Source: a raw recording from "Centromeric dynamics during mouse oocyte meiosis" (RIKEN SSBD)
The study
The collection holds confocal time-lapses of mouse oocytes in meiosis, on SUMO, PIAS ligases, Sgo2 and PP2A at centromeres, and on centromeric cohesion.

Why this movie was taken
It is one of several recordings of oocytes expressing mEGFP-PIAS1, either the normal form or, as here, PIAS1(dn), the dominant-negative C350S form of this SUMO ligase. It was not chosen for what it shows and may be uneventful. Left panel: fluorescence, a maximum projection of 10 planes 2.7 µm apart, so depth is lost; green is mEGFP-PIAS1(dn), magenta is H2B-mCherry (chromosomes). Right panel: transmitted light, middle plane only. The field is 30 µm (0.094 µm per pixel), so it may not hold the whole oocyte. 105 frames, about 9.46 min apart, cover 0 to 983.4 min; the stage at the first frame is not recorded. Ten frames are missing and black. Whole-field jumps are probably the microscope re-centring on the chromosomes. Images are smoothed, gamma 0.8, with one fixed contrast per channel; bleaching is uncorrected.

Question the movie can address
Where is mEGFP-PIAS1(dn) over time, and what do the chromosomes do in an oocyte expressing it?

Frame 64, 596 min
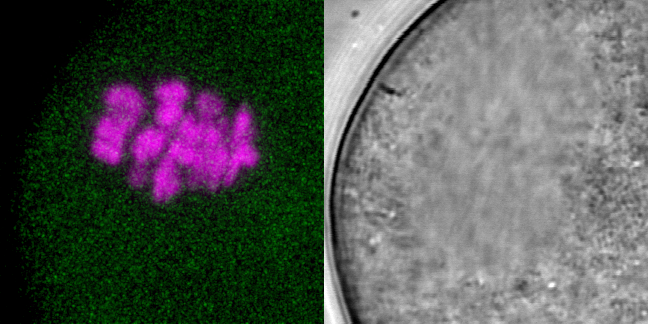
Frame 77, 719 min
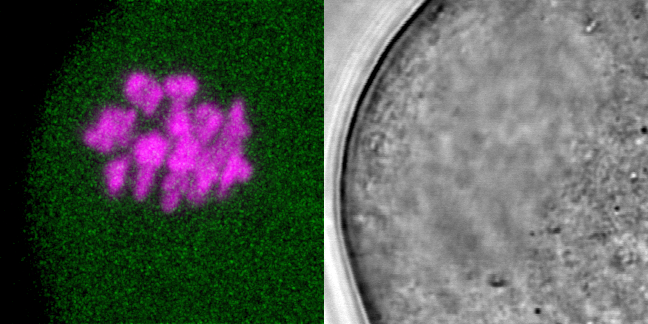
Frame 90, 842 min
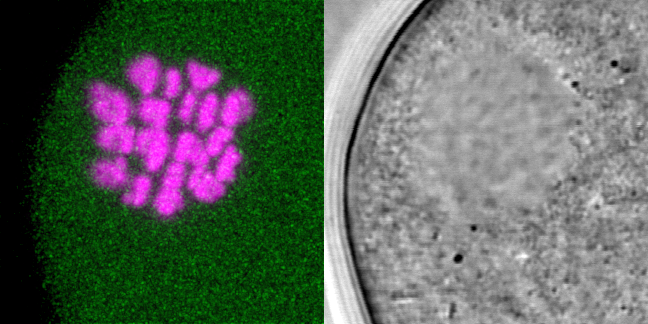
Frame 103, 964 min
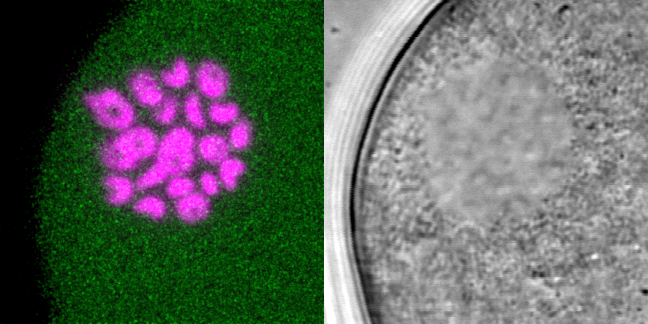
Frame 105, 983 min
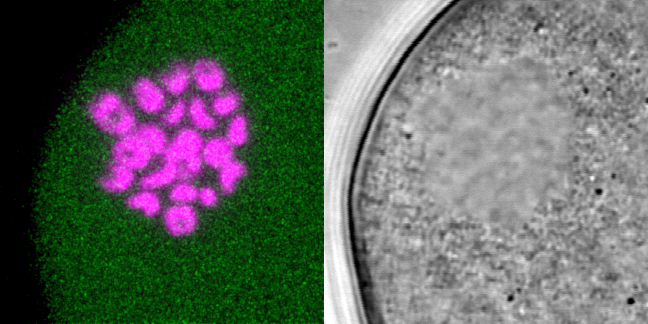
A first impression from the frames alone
Homologues stay joined for about 930 min after nuclear breakdown despite a plate-like arrangement. Seen: bivalents form a narrow band by 520 min, and about 20 bodies remain at 983 min with no separating sets. My notes put anaphase at about 7-10 h after breakdown in five companion oocytes, two of them with the same mutant. Inference: either APC/C is restrained by the checkpoint or separase cannot resolve arm cohesion; spindle failure or photodamage would look alike. A borderline dominant-negative dose effect is possible, since mutant protein keeps accumulating here, but one oocyte cannot show it.

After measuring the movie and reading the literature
One mutant-PIAS1 oocyte never finishes its first division
One mouse egg cell of four making a blocked form of the SUMO enzyme PIAS1 kept its chromosome pairs joined for over 15 hours after its nucleus dissolved, while the other three and three cells with normal PIAS1 separated theirs after about 7 to 10 hours; why this one failed was not tested.

The cause of this arrest could not be tested: the movie has no checkpoint, securin, cyclin B or separase marker, no drug arm and no uninjected control. What follows is one oocyte's history and an inference.

Seen. Mouse oocytes should separate paired homologues several hours after the nucleus breaks down. In L22, which expresses dominant-negative PIAS1, they are still joined at 983 min, at least 926 min after breakdown. Counting about 20 bodies would not prove this, since a divided oocyte holds about 20 too. The amount of chromatin does. The test that finds H2B falling to 0.45-0.59 in 3 of 3 sister PIAS1(dn) oocytes finds nothing below 0.86 in L22, which ends with almost twice their chromatin area (131 against 67-76 µm²). Late bodies are rings and crescents larger than MII chromosomes. Black frames are isolated, so no division was skipped. A band about 8.5 µm thick exists near 490-540 min, but the set later looks round; turning end-on and spindle shrinkage cannot be separated in a projection.

It does not repeat. This is 1 of 7 oocytes, 1 of 4 with the mutant. The other three mutant oocytes divided about 7.2-7.5 h after breakdown, and three with normal PIAS1 after about 7-10 h. Fisher p = 1.

Inferred. The simplest reading is a sporadic metaphase-I arrest in one injected, repeatedly imaged oocyte (about 65%). Whether APC/C is held by the checkpoint is untested. Some measurements do not help this reading. L22 formed its band later than two mutant sisters, but L27 divided on time although it was 11-12.5 µm thick at all times sampled, so slow alignment does not explain the failure. Bivalents look stretched, which suggests tension. Active separase failing on arm cohesion is unlikely, as no anaphase stretching, bridges or furrow is seen; L11, with normal PIAS1, shows what lagging looks like.

Dose. By a noise-based scale L22 is about 1.4-1.8 times above the other mutant oocytes before they divide. The scale is indirect and ranking first of four has a one-in-four chance. Normal-PIAS1 oocytes read higher and divide, which does not exclude a mutant-specific effect.

Literature. The probable source, Ding et al. 2018, could not be read; a citing paper gives its point as PIAS keeping pericentromeric cohesin after anaphase I. The nearest opened paper reports reduced polar-body extrusion with Aurora-B SUMO-site mutants; SENP3 loss gives a related failure. Nothing beyond a single undivided oocyte is new here. The observation is real; its meaning is probably ordinary.

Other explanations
1. Dose effect of PIAS1(dn), about 12%. Display scaling differs per movie, so relative photon level was estimated from the noise-to-mean slope. For: L22 is highest of 4 at each time before division: 4.4 against 2.5-2.9 (f28-32), 4.9 against 3.1-3.2 (f38-42), 5.2 against 3.2-3.8 (f45-49). Against: indirect scale (projection, compression, gamma, no autofluorescence subtraction); first of four by chance is 1 in 4; normal-PIAS1 oocytes read 9.7-10.7 at f45-49 and 3 of 3 divide, though that does not exclude a mutant-specific effect. L27 and L20 exceed 5.2 later, but only after dividing. Needed and missing: many oocytes with calibrated intensity.

2. Spindle failure or photodamage, about 15%. For: the clear zone looks smaller late. Against: bivalents stay in an ordered set and 6 of 6 others divided under the same imaging. The late change could be the spindle turning end-on, and the measure is unstable.

3. Separase active but unable to resolve arm cohesion, about 6%. Against: no stretching anaphase or furrow seen in L22; L11 (normal PIAS1) shows lagging and bridges at f67-73. Not tested: no separase marker, and a complete cohesion block could look static.

4. Division missed or polar body outside the field, under 2%: no lasting halving of H2B or area and no gap over 19 min.

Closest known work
Nearest opened: PMC11496499: Aurora-B SUMO-site mutants reduce polar-body extrusion in mouse oocytes and disturb spindle and alignment; it cites reduced extrusion after loss of UBC9 or SENP7. Same: SUMO perturbation, failed first division. Different: population data, another target, no PIAS mutant. What is left as new: only that one oocyte with PIAS1(dn) failed, with no evidence that the mutant is the cause.

PMC4616058 (opened): SENP3 knockdown blocks nuclear breakdown and the first polar body, with a defective spindle and a working checkpoint. Different: SUMO protease, clear spindle damage.

PMC13490734 (opened): denuded oocytes given mild DNA damage extruded polar bodies in 73.7 ± 10.8%, so about a quarter did not; arrest of cumulus-enclosed ones was rescued by the Mps1 inhibitor reversine. Different: treated cells, so only a rough guide to a base rate.

PMC13192740 (opened): strong cohesion in juvenile oocytes gives lagging and polar-body retraction in 16.6%. Different: anaphase is attempted.

PMC12436617 (opened): cites the source; checkpoint is shut off progressively from about 4 h after breakdown.

PMC8586017 (CENP-V loss, metaphase-I arrest) and PMC5222697 (PIAS/GEI-17, worm congression): abstracts only.

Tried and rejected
- Body count as proof of bivalents: rejected, MII also has about 20; area and body size used.
- Late congression as the cause: weakened by L27, which divided without a band thinner than 11 µm at the sampled times.
- 'Narrowest plate before f49': discarded; its minima fall at f13-16 in all seven movies, where only part of the scattered bivalents is in the main cluster.
- Direct comparison of green display levels: rejected, contrast is set per movie. The noise-slope scale is approximate: L22's slope was 0.0205 in a check and 0.0147; L22 still ranked first near f50.
- H2B fall as an automatic detector: fails for L11 and L15.
- Clear-zone size as spindle length: touches the edge in most frames, unstable in L29.
- Late H2B rise: confounded by saturation, also seen in companions.
- A check crashed; a check could not open other7, viewed by script in a check.

Could the processing have made this? Maximum projection can overlay sets of chromosomes and change apparent plate thickness, so thickness, roundness and stretch are uncertain; it should not hide the lasting loss of half the chromatin when a polar body forms, which the same projection shows in 3 of 3 dn companions. Smoothing, gamma and saturation affect sizes and intensities but not the absence of a fall. The file runs to 983 min, so a division after that cannot be excluded.

